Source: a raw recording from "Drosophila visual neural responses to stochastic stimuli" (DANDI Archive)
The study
The authors altered ion channel expression in single neuron types of the fly's motion-detection circuit and imaged neurons by two-photon microscopy while living flies viewed visual stimuli, to ask how input timing sets the speed tuning of motion detection.

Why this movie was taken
It is one recording of many, covering different cell types and manipulations, and was not chosen for what it shows; it may be uneventful. It shows the optic lobe of a living female Drosophila melanogaster with RNAi against the potassium channel slowpoke in Mi1, an excitatory medulla input to T4 cells. The single grey panel is GCaMP6f fluorescence in Mi1 neurons (brighter when calcium rises; 930 nm excitation). The clip is a late excerpt (raw frames 10499-11278 of 11576), 4 raw frames averaged per frame, about 0.31 s apart, 0 to 59.69 s, assuming 13 Hz imaging (the series header says 3 Hz, taken to be an error). What was shown to the fly during the clip is not stored. Horizontal stripes or uniform flicker are probably stray stimulus light. Frames appear already motion-corrected, so black margins and jumps can occur; 24 raw frames were shifted back. Light smoothing, fixed contrast, enlarged 2x; scale not recorded; orientation may be rotated or mirrored.

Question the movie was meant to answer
How does calcium-reported activity in Mi1 neurons behave over time, during a visual-stimulus session, when slowpoke is targeted by RNAi?

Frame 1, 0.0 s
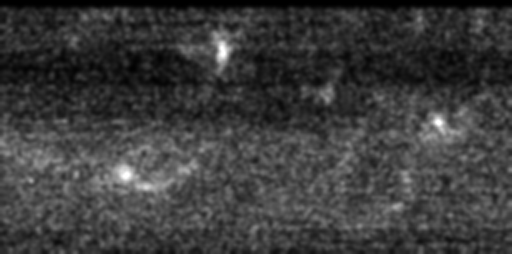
Mi1 neurons are columnar cells of the medulla, about one per visual column. In other work, light makes photoreceptors hyperpolarize L1, so L1 releases less glutamate; Mi1 is freed from inhibition and depolarizes, with GABA receptors also helping to make it respond to brightening [PMC6845231]. Calcium then enters, and Mi1 releases acetylcholine from its terminals in layers M9-M10 onto T4 dendrites. T4 computes the direction of moving bright edges by comparing inputs with different time courses, so Mi1's speed matters.

Slowpoke is a BK potassium channel that opens with depolarization and calcium and helps pull the membrane back down. Losing it would probably prolong or reshape Mi1's response, though this clip has no control for comparison and the strength of the knockdown is not shown.

At the start, GCaMP6f signal is concentrated in a few Mi1 processes: three bright, compact spots, one continuing into a curved neurite-like arc and another surrounded by fainter branches, with several weaker patches between them. These are probably varicosities or arbor parts cut by the thin optical section, but their layer cannot be identified. A single frame cannot separate raised calcium from dense indicator or high resting fluorescence, so brightness here is only a baseline. The broad horizontal bands are probably stray stimulus light rather than neural activity.

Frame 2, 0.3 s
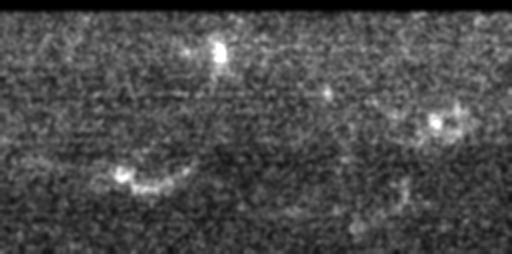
Several Mi1 processes probably report slightly higher calcium, although a small axial movement of the brain could produce the same change. The curved neurite now stands out as a nearly continuous process running from its bright varicosity, even though the stray-light background around it has dimmed, so added stimulus light cannot explain its clarity. Fine branches beside the varicosity on the opposite side of the field are also sharper and partly ring it, while the patch between the main varicosities has shrunk to a dot.

These mixed changes fit a slightly different optical section through the arbors, and the margin shift shows that the tissue moved or was realigned. If calcium did rise, Mi1 depolarization opening voltage-gated calcium channels would be the likely source. One 0.3 s step cannot separate these explanations or reveal an effect of slowpoke RNAi.

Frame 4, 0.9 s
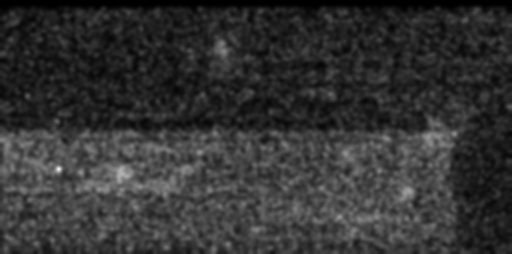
This dropout is mostly a failure of frame alignment, not Mi1 cells falling silent. At 0.6 s the main varicosities were still bright, although the branches around one had blurred into a haze and the curved neurite had begun to fade. At 0.9 s some of the averaged raw frames were probably shifted ones that had been moved back, leaving empty tissue beyond a straight edge and along one side. The compact varicosity lies in that part-empty region: the tissue around it loses about half its light, and the varicosity falls to about a third. The branched arbor lies at the same border and fades too.

The curved neurite is inside the fully covered region, yet its varicosity also falls by almost half. Blurring from unequal shifts, a changed optical section or a real calcium fall could cause that. A darkening stimulus could let L1 inhibit Mi1 more strongly, closing calcium channels while pumps clear calcium, and GCaMP6f can fall appreciably in 0.3 s. Because lost coverage explains most of the drop, it cannot be read as Mi1 decay kinetics or an effect of slowpoke RNAi.

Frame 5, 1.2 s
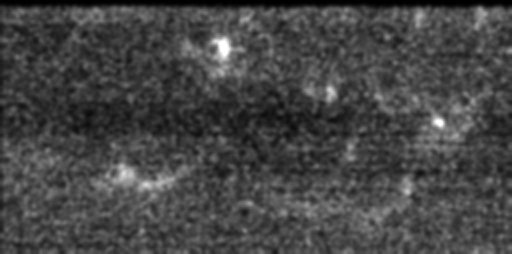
The Mi1 arbors are fully covered again, which supports misaligned raw frames as the main cause of the 0.9 s dropout. Within one 0.3 s step, the straight-edged region disappears and the main varicosities, the curved neurite and the branches around the varicosity on the opposite side all reappear at nearly their former places. Fine processes partly encircle the brightest varicosity again, so thin, dim branches returned along with the strongest sites.

The recovery is uneven in the way lost coverage predicts: the compact varicosity and branched arbor, which lay in or at the edge of the part-empty region, return to their level of 0.6 s, whereas the curved neurite, which stayed covered, gains less and remains a little weaker. A calcium rise remains possible as a smaller contribution: GCaMP6f can brighten this quickly, and a full-field light increment could relieve many Mi1 columns of L1 inhibition at once. This dip and rebound is therefore not a usable measure of Mi1 speed or of slowpoke loss.

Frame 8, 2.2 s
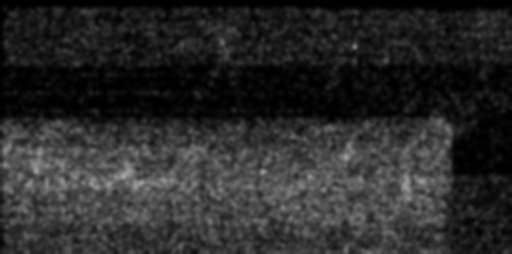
Between the two dropouts, one Mi1 arbor probably reported a local calcium rise or came more fully into the imaged plane. At 1.5 s its varicosity and neighbouring branches brighten together, and the branches stay visible at 1.8 s. Meanwhile the curved neurite thins and fades, so the cells did not brighten uniformly. The varicosity also changes outline, which favours a shifted optical section, although independent column activity could contribute.

At 2.2 s the strongest varicosities nearly vanish, but this is unlikely to be Mi1 silencing. A band of tissue falls almost to black, below its usual background, beside a brighter region with straight edges, as at 0.9 s. L1 inhibition could lower calcium but would not draw such borders; averaging raw frames that were shifted back, with their lost parts empty, would. Two small processes and a trace of the curved neurite lie inside the covered region and remain near their former places. This dip does not measure Mi1 kinetics.

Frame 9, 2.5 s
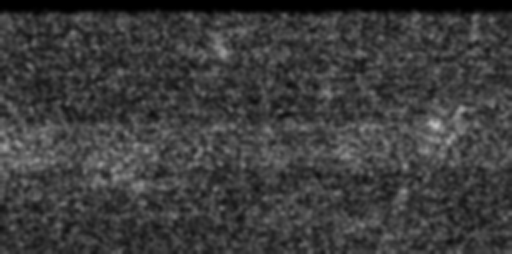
The Mi1 arbors remain faint at 2.5 s even though the whole tissue is covered again. The straight-edged region and black band are gone, yet the branched arbor returns only as a soft smudge with traces of branches, and the other formerly strong sites are diffuse patches at less than half their level of 1.5 s. No long neurite can be followed without gaps. Lost coverage alone therefore cannot explain this frame.

A shared calcium fall is possible, since a darker screen would strengthen L1 inhibition across many columns. More probably, the section now cuts the arbors differently or averaging has blurred them, because outlines as well as brightness are lost while the tissue background is close to normal. A few fainter processes lie close to where they were at 2.2 s, so at least some Mi1 membrane stayed in view. Neither reading gives evidence of slowed Mi1 recovery after slowpoke RNAi.

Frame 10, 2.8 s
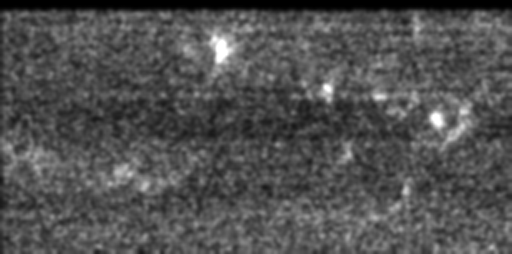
Several Mi1 arbors brighten together in one 0.3 s step, probably because focus or alignment is restored, although a shared calcium rise could contribute. The compact varicosity, then a faint smudge, becomes about four times stronger and is among the brightest sites, with short stubs of process around it. The branched arbor becomes more compact and more than doubles, and its neighbouring branch is clearer. A small bouton-like spot between the main varicosities also returns, and short pieces of other neurites reappear. All lie close to their earlier positions.

The weaker patches on the other side of the field gain less, and the tissue background rises only modestly, so excitation or detection did not simply rise everywhere. Relief from L1 inhibition in some columns could add calcium to their Mi1 cells, but sharper outlines favour restored focus or alignment. This rebound still says nothing reliable about response speed after slowpoke RNAi.

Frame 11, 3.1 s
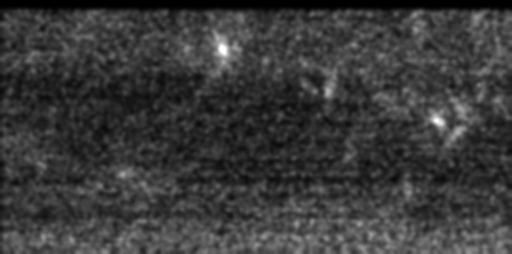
The Mi1 cells show no clear shared calcium event here; most of the change probably comes from a new optical section and less stray light. The two strongest varicosities stay in place but shrink to smaller cores, while the branch beside one of them remains visible as separate short pieces. The small site between them dims and lengthens into a thin process with a fainter stub alongside, so the "bouton-like spot" of the 2.8 s note may instead be a neurite cut at a different depth.

The weak arbor patches on the opposite side fade as the tissue around them darkens in a broad band, so lost background light explains part of their drop. Stronger L1 inhibition could also lower calcium in those Mi1 columns, but it would not reshape processes or darken unlabelled tissue. The fading gives no usable measure of Mi1 decay after slowpoke RNAi.

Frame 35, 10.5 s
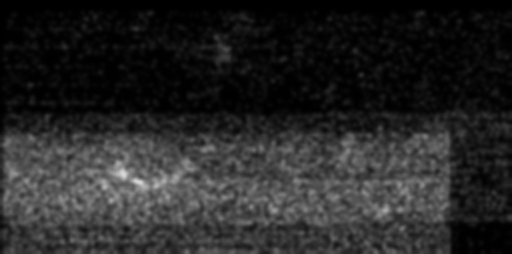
Mi1 activity probably shifts between two groups of processes as the visual stimulus changes phase. Regular striping, which suggests a different pattern of screen light, begins at 4.0 s and ends by 9.2 s. As it begins, the curved neurite and its varicosity fade to about a third of their usual signal and stay low. The branched arbor and its fine branches brighten by about 5 s, and the compact varicosity strengthens to a peak near 8 s. When the striping ends, the curved neurite returns by 9.8 s while the branched arbor is weaker.

That timing fits columns receiving different light: some Mi1 cells would be released from L1 inhibition while others are held down. Nearby branches also change shape, so the brain may tilt slightly as the stimulus changes, and without the stimulus record the link is an inference.

At 10.5 s both main arbors are nearly lost in a band darker than normal tissue. This is another straight-edged disruption, like those at 0.9 and 2.2 s, so the loss is missing coverage rather than inhibition. The curved neurite lies in the covered region and stays bright with two beads, continuing its return. None of this isolates an effect of slowpoke RNAi.

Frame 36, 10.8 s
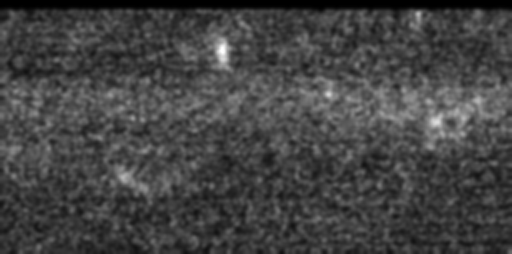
The Mi1 arbors return to view together, so their near-loss at 10.5 s was a disrupted frame rather than shared inhibition by L1. As the straight-edged disruption clears, the compact varicosity is bright again, the small site between the arbors reappears as a dot, and the branched arbor regains its varicosity with fine processes partly ringing a dark gap, perhaps filled by unlabelled neurites. All lie close to their earlier positions.

The curved neurite moves the other way, though only modestly: its beads fade to one short, dim segment and the far part of the arc is barely traceable. Calcium could have fallen there, since GCaMP6f can dim noticeably in 0.3 s, but the surrounding background also darkens and the change coincides with the end of the disruption. The neurite remains well above its level during the striped phase, so this small dip does not undo its return. Neither change measures Mi1 kinetics after slowpoke RNAi.

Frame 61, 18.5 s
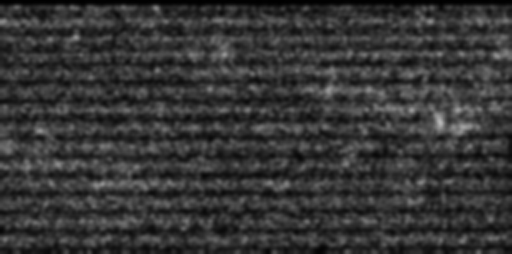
Mi1 neurons probably repeat the exchange seen in the first striped phase, which points to stimulus-linked activity. Until 13.8 s the curved neurite stays bright and the branched arbor is mostly weaker than in the earlier striping. Striping returns at 14.2 s. The branched arbor brightens at once, and a long, thin neurite below it with its varicosity peaks at 14.5 s. The compact varicosity is strong by 15.1 s, and the small site between the arbors peaks at 15.7 s. Over the same second the curved neurite falls to well under half its former signal.

If the stimulus released L1 inhibition in some columns but not others, Mi1 cells would depolarize in such a pattern. The processes also change shape, so a tilt of the section that follows the stimulus cannot be excluded, but the same two groups trading places at two stripe onsets makes random drift a poorer explanation.

The long neurite and the small site fade by about 17.5 s, and by 18.5 s nearly all sites are faint, although the stripes persist and no straight-edged disruption is present. Renewed L1 inhibition, adaptation or a margin shift showing tissue movement could explain this. Without the stimulus record or a control, slowed recovery after slowpoke RNAi cannot be judged.

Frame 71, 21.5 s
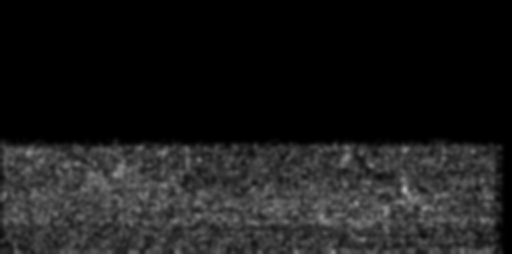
Mi1 processes again trade activity as the stimulus phase changes, before the recorded tissue is largely lost at 21.5 s. The main arbors had partly recovered by 18.8 s. As the striping ends at about 19 s, the curved neurite and its varicosity brighten, for the second time at the end of a striped phase. The branched arbor and the small site stay mostly weak. This repetition favours stimulus-linked calcium over chance refocusing, though a stimulus-linked tilt remains possible.

Straight-edged disruptions at 19.1 and 19.4 s cut the coverage of the main arbors, so their dimming there is not inhibition by L1. At 20.0 s nearly every site is weak with broad dark light bands but no such edge.

At 21.5 s the strongest varicosities are missing because the averaged raw frames were shifted and moved back, leaving their part of the field empty. The tissue that remains is still in register, with the short neurite near its earlier place. A real jerk of the brain could produce this, but so could alignment misled by the changing light bands; the movie does not show that the brain moved. No Mi1 decay or slowpoke effect can be measured here.

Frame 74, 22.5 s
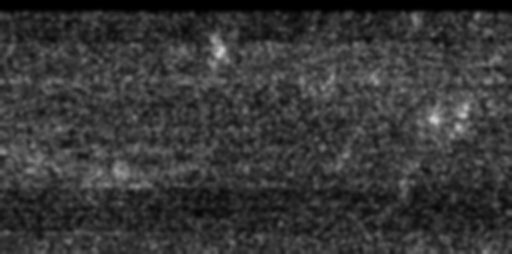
The main Mi1 arbors are covered again after about a second of lost recording. The compact varicosity returns dimly at 22.2 s and brightly at 22.5 s. The branched arbor reappears near its earlier place, first as one spot at the edge of the displaced region, then with a beaded branch beside it. At 21.8 s almost no process could be followed, so refocusing or poor alignment probably accompanied the shift.

At 22.2 s the compact varicosity lies in a strip that is dim but not empty, as expected if only some of the averaged raw frames covered it. This supports unequal frame shifts, more than L1 inhibition, as the source of the straight-edged disruptions. It does not tell whether the brain jerked or the alignment slipped.

The short neurite that was clear at 21.5 s is now faint in nearly the same place. Its calcium may have fallen, but a changed optical section is as likely. The rebound therefore reveals neither Mi1 response speed nor a slowpoke effect.

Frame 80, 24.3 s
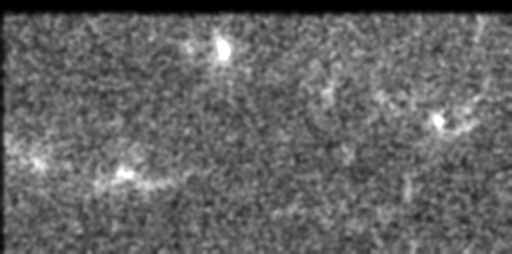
Mi1 neurons in several columns probably raised calcium together at 24.3 s, making this the best candidate so far for a shared response, although refocusing could also produce it. The main arbors brightened unevenly at 23.1 s, then faded almost to background by 23.7 s. At 24.0 s they were still weak, even though the tissue background had already brightened and lost its bands. One step later the compact varicosity, the branched arbor, and the varicosity with the curved neurite all brighten far more than the background.

If the bands are stray light from a changing stimulus, their loss could mark a steadier, brighter screen. Light would then relieve Mi1 of L1 inhibition across columns, and calcium would follow within about 0.3 s.

However, at 24.0 s the compact varicosity was only a thin, bent process, and the margins shift by 24.3 s, so the section probably changed too. Without the stimulus record or a control, neither the rise nor the preceding fade measures a slowpoke effect.

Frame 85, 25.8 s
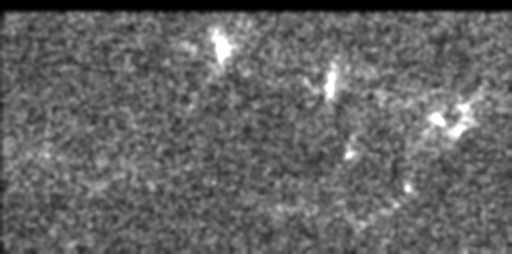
Under a steady bright background, Mi1 processes in different columns probably change calcium at different times, although a tilt of the section could add to this. The varicosity with the curved neurite stays bright at 24.6 s, breaks into faint pieces by 24.9 s and is lost by 25.5 s. Meanwhile a beaded neurite below the branched arbor peaks at 24.9 s, fine branches beside that arbor at 25.2 s, and the arbor itself at 25.5 s, resolving into several bright spots around a dark gap. The small site between the main arbors becomes a bright rod at 25.8 s. The compact varicosity stays bright throughout.

The background remains even, so stray light or disrupted frames cannot explain this, and the arbors that stay bright keep their places. A bright pattern crossing the columns could release different Mi1 cells from L1 inhibition in turn, and a transient response to the light step could explain the curved neurite's fade. The same two groups exchanged brightness when striping began near 4 and 14 s, which favours a link to the stimulus. Newly traceable neurites keep refocusing possible, so the fade is not a usable decay time for slowpoke RNAi.

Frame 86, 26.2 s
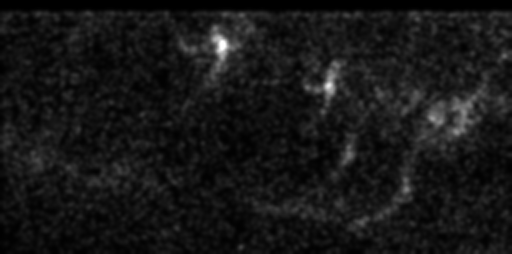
The light reaching the detector probably dropped sharply, as if the stimulus screen had darkened, leaving Mi1 processes visible by their own GCaMP6f signal. The tissue background falls almost evenly across the field, with no straight-edged disruption, so the fall is not itself Mi1 silencing. Thin processes now stand out: the compact varicosity has a side branch and a tapering tail, and the beads below the branched arbor join into a curved neurite leading up toward it. Some of these were probably hidden by background noise before, so the beaded neurite in the 25.8 s note may have been a longer process only partly seen.

The branched arbor appears to dim by more than the lost background, while the compact varicosity keeps a bright core. If the screen did darken, L1 would inhibit Mi1 and reduce calcium entry, perhaps unequally between columns. A shifted section could do the same, so a single step gives no decay time to relate to slowpoke RNAi.

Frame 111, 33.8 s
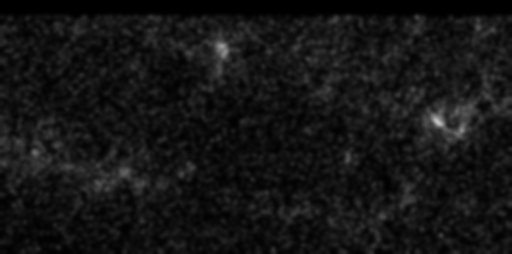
Mi1 processes brighten one group after another over several seconds, probably through slow, staggered calcium changes, with a change of focus not excluded. By 27.4 s the main arbors, the rod between them and the long neurite below the branched arbor have all dimmed. Processes leading into the curved neurite then brighten into an arc that is clearest at about 30 s. The compact varicosity rises next, about threefold, and is brightest at 32.3 s with a star-shaped outline. It weakens by 33.8 s, when the branched arbor, dim since 27 s, shows a bright V.

The background is dark and nearly even, so stray light cannot explain these changes, and the tissue hardly shifts sideways. The order runs across the field from the arc's side to the branched arbor's side, as expected if a dim or slow visual pattern released neighbouring columns from L1 inhibition in turn. Drift through the optical section could also produce an ordered exchange.

The rod and long neurite stay largely lost, with only brief traces, despite the dark background, so low calcium or a changed section probably hides them. The slow time course cannot be assigned to slowpoke RNAi.

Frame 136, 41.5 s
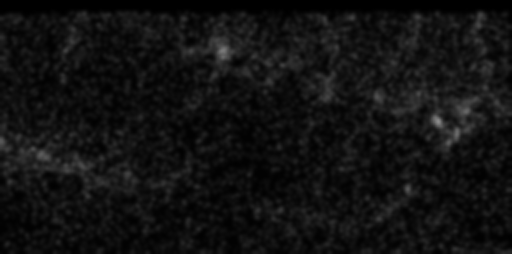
Mi1 arbors fire in sequence across the field within about a second, the clearest calcium event so far. The branched arbor rises first, with a smaller peak at 36.0 s. The long neurite below it then flares at 37.2 to 37.5 s, and the arbor, its neighbouring looped process and a small spot above the neurite peak at 37.5 s. At 37.8 s the branched arbor has already dropped to about a third while the small site and the curved neurite with its varicosity peak. The compact varicosity peaks last, at 38.2 s, nearly doubling. Most sites have dimmed by 38.5 s. The branched arbor and long neurite recover weakly at 39 to 41 s before fading again.

The tissue stays almost in register through the rise, and the dim outlines of the arbors are traceable before and after, so a single focal shift cannot easily light neighbouring groups in order. A bright edge moving over the eye would do so, by releasing one column after another from L1 inhibition. The stimulus record is missing, so this remains an inference.

Each flare lasts about 0.3 to 0.6 s at half height, at the limit of the averaging. Without a control, such brief signals cannot show whether slowpoke RNAi changed Mi1's decay.

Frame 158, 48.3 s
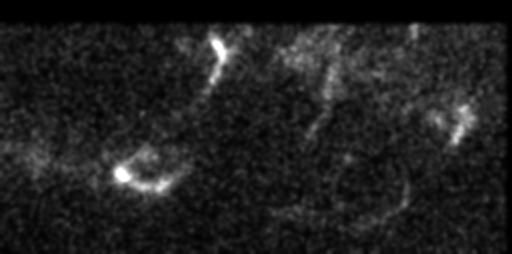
Mi1 neurons in several columns probably raise calcium in a staggered sequence again, now starting with the compact varicosity. All arbors stay weak and flickering until 46.2 s. By 47.1 s the compact varicosity, with a thin tail, and the branched arbor are bright, while the curved neurite's side shows only diffuse haze. At 48.3 s the curved neurite and its varicosity flare into an open loop, doubling in one 0.3 s step. The small site between the main arbors also jumps and draws out into a longer neurite. The compact varicosity is still near its peak, and the branched arbor has dimmed somewhat.

The arc's lower limb was already traceable at 43.7 s and from 47 s, and the tissue stays in register, so that process was in view before it flared. This favours calcium entry after release from L1 inhibition. The haze sharpening into a loop leaves some refocusing possible.

The curved neurite follows the compact varicosity, whereas near 38 s the compact varicosity came last. A stimulus moving in another direction could reverse the order. Without stimulus timing or a control, this rise does not reveal slowpoke's effect.

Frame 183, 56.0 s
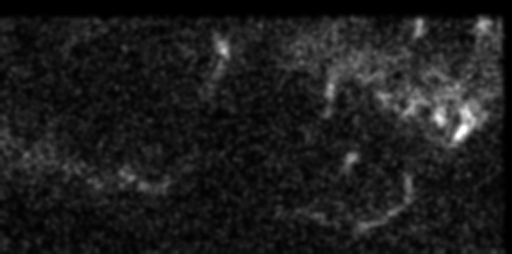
Mi1 activity sweeps across the columns twice in this interval, from the compact varicosity's side to the branched arbor's side. The first sweep is the completion of the 48.3 s event. At 48.6 s the small site, a spot below it, the looped process and the branched arbor flare while the compact varicosity collapses. The long neurite below the branched arbor peaks at 48.9 s. Most of this is gone by 49.5 s.

Signals then stay weaker and flickering, with the branched arbor rising early, at 54.8 s. At 55.4 s the compact varicosity with its tail and the curved neurite's loop flare together, the strongest signals either has shown. By 55.7 s both are falling and the small site, the spot below it and the looped process peak. By 56.0 s the branched arbor peaks beside a mesh of fine branches, while the compact varicosity and loop are back near their resting level.

The tissue moves by no more than about two pixels, and unlabelled tissue brightens only slightly, so neither focus nor stray light easily explains the order. A bright edge crossing visual space would release neighbouring Mi1 columns from L1 inhibition in this way. The sub-second flares are brief, but without stimulus timing or a control slowpoke's effect remains unmeasured.

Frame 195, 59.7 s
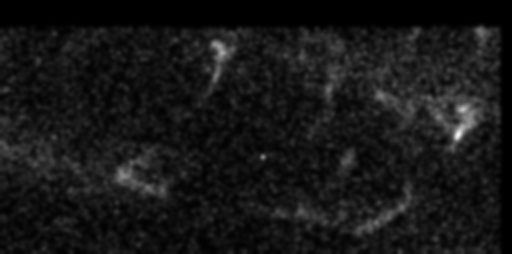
The sweep of Mi1 activity finishes at the edge of the field, and the branched arbor's group falls quiet within about 0.6 s. At 56.3 s a process beyond the branched arbor flares, last in the sequence, while the arbor itself is already dimming. By 56.6 s the arbor and its mesh are nearly gone, while the compact varicosity is slightly clearer, so detection did not fail everywhere. Renewed L1 inhibition, or simply the passing of the stimulus, could let calcium channels close in these columns.

A weaker rise follows. The compact varicosity peaks at 57.2 s, the long neurite at 57.5 s, and the branched arbor and curved loop by 57.8 s. The arbor dims at 59.1 s and partly recovers at 59.7 s around the same dark gap, as expected if calcium fluctuated in one arbor. The mesh returns only in fragments, so it may belong to other Mi1 cells or another depth. The small site draws out into a longer neurite at 58.5 to 59.1 s as the arbor dims, and the top margin widens, so slow drift still contributes.

The clip shows column-by-column Mi1 activity that twice reached the arbors in spatial order, but without stimulus timing or controls it does not show whether slowpoke RNAi slowed it.

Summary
Mi1 neurons relay brightness increments in each visual column. In other work, light quiets L1 and relieves Mi1 of its glutamatergic inhibition; Mi1 depolarizes, calcium enters, and it releases acetylcholine onto T4. Slowpoke, a calcium- and voltage-activated potassium channel, would normally help repolarize Mi1.

Until about 24 s, light bands alternate with regular striping (4.0-9.2 and 14.2-19 s). The curved neurite falls to about a third to two fifths of its signal in both striped phases and returns after each, while the branched arbor and small site are generally stronger during the second. Straight-edged dropouts (0.9, 2.2, 10.5, 19.1-19.4 and 21.5-22.2 s) come from raw frames that were shifted and moved back with empty parts; they are not Mi1 silencing, and whether the brain itself jerked is not shown. The background brightens evenly at 24.3 s, when several arbors light up together, and drops about tenfold at 26.2 s.

In the dark that follows, Mi1 arbors flare in sequence three times. Near 37.5 s activity passes from the branched arbor and long neurite to the small site and curved neurite, and last to the compact varicosity (38.2 s). Near 48.5 and 55.7 s it passes the other way, from the compact varicosity and curved neurite through the small site to the branched arbor's side. Each sweep takes roughly one to two seconds, and most flares last 0.3-0.6 s. These are probably calcium rises, since the tissue stays almost in register.

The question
Partly, for activity over time; not at all for the effect of slowpoke RNAi. Mi1 signals are neither unison nor random: groups of processes light up one after another across the field, in both directions, as expected if moving edges crossed neighbouring columns. Their earlier exchange at stripe onset and offset also suggests stimulus-linked activity. The stimulus is not recorded, so both links are inferences, and slow drift and some change of focus contribute. The return of strong signals late in the clip shows that the cells had not simply bleached. Without stimulus timing, a control genotype, confirmed knockdown or finer time sampling, neither response nor decay speed can be assigned to slowpoke loss.

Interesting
1. The order of the flares reverses: the compact varicosity is last near 38 s but leads near 48 and is among the first at 55 s. Edges moving in opposite directions would explain this; a change of focus would have to tilt in opposite senses within a second. Confidence is high for the order, moderate for the cause. Synchronizing the recording with the stimulus and mapping receptive fields would test it.

2. The curved neurite dims in both striped phases while other processes hold or gain. Its column may be held down by L1 or by its surround, or the brain may tilt with the stimulus. Confidence is high for the repetition, low for its cause. A calcium-insensitive second label would separate calcium from movement.

3. The branched arbor often rises earlier than its place in the sweep predicts, near 36, 47 and 54.8 s, before flaring with its neighbours. It may receive additional input, or weakened BK current may make it more excitable. Confidence is low. Recording the same stimuli in control and RNAi flies, then restoring slowpoke with an RNAi-resistant transgene, would test this.

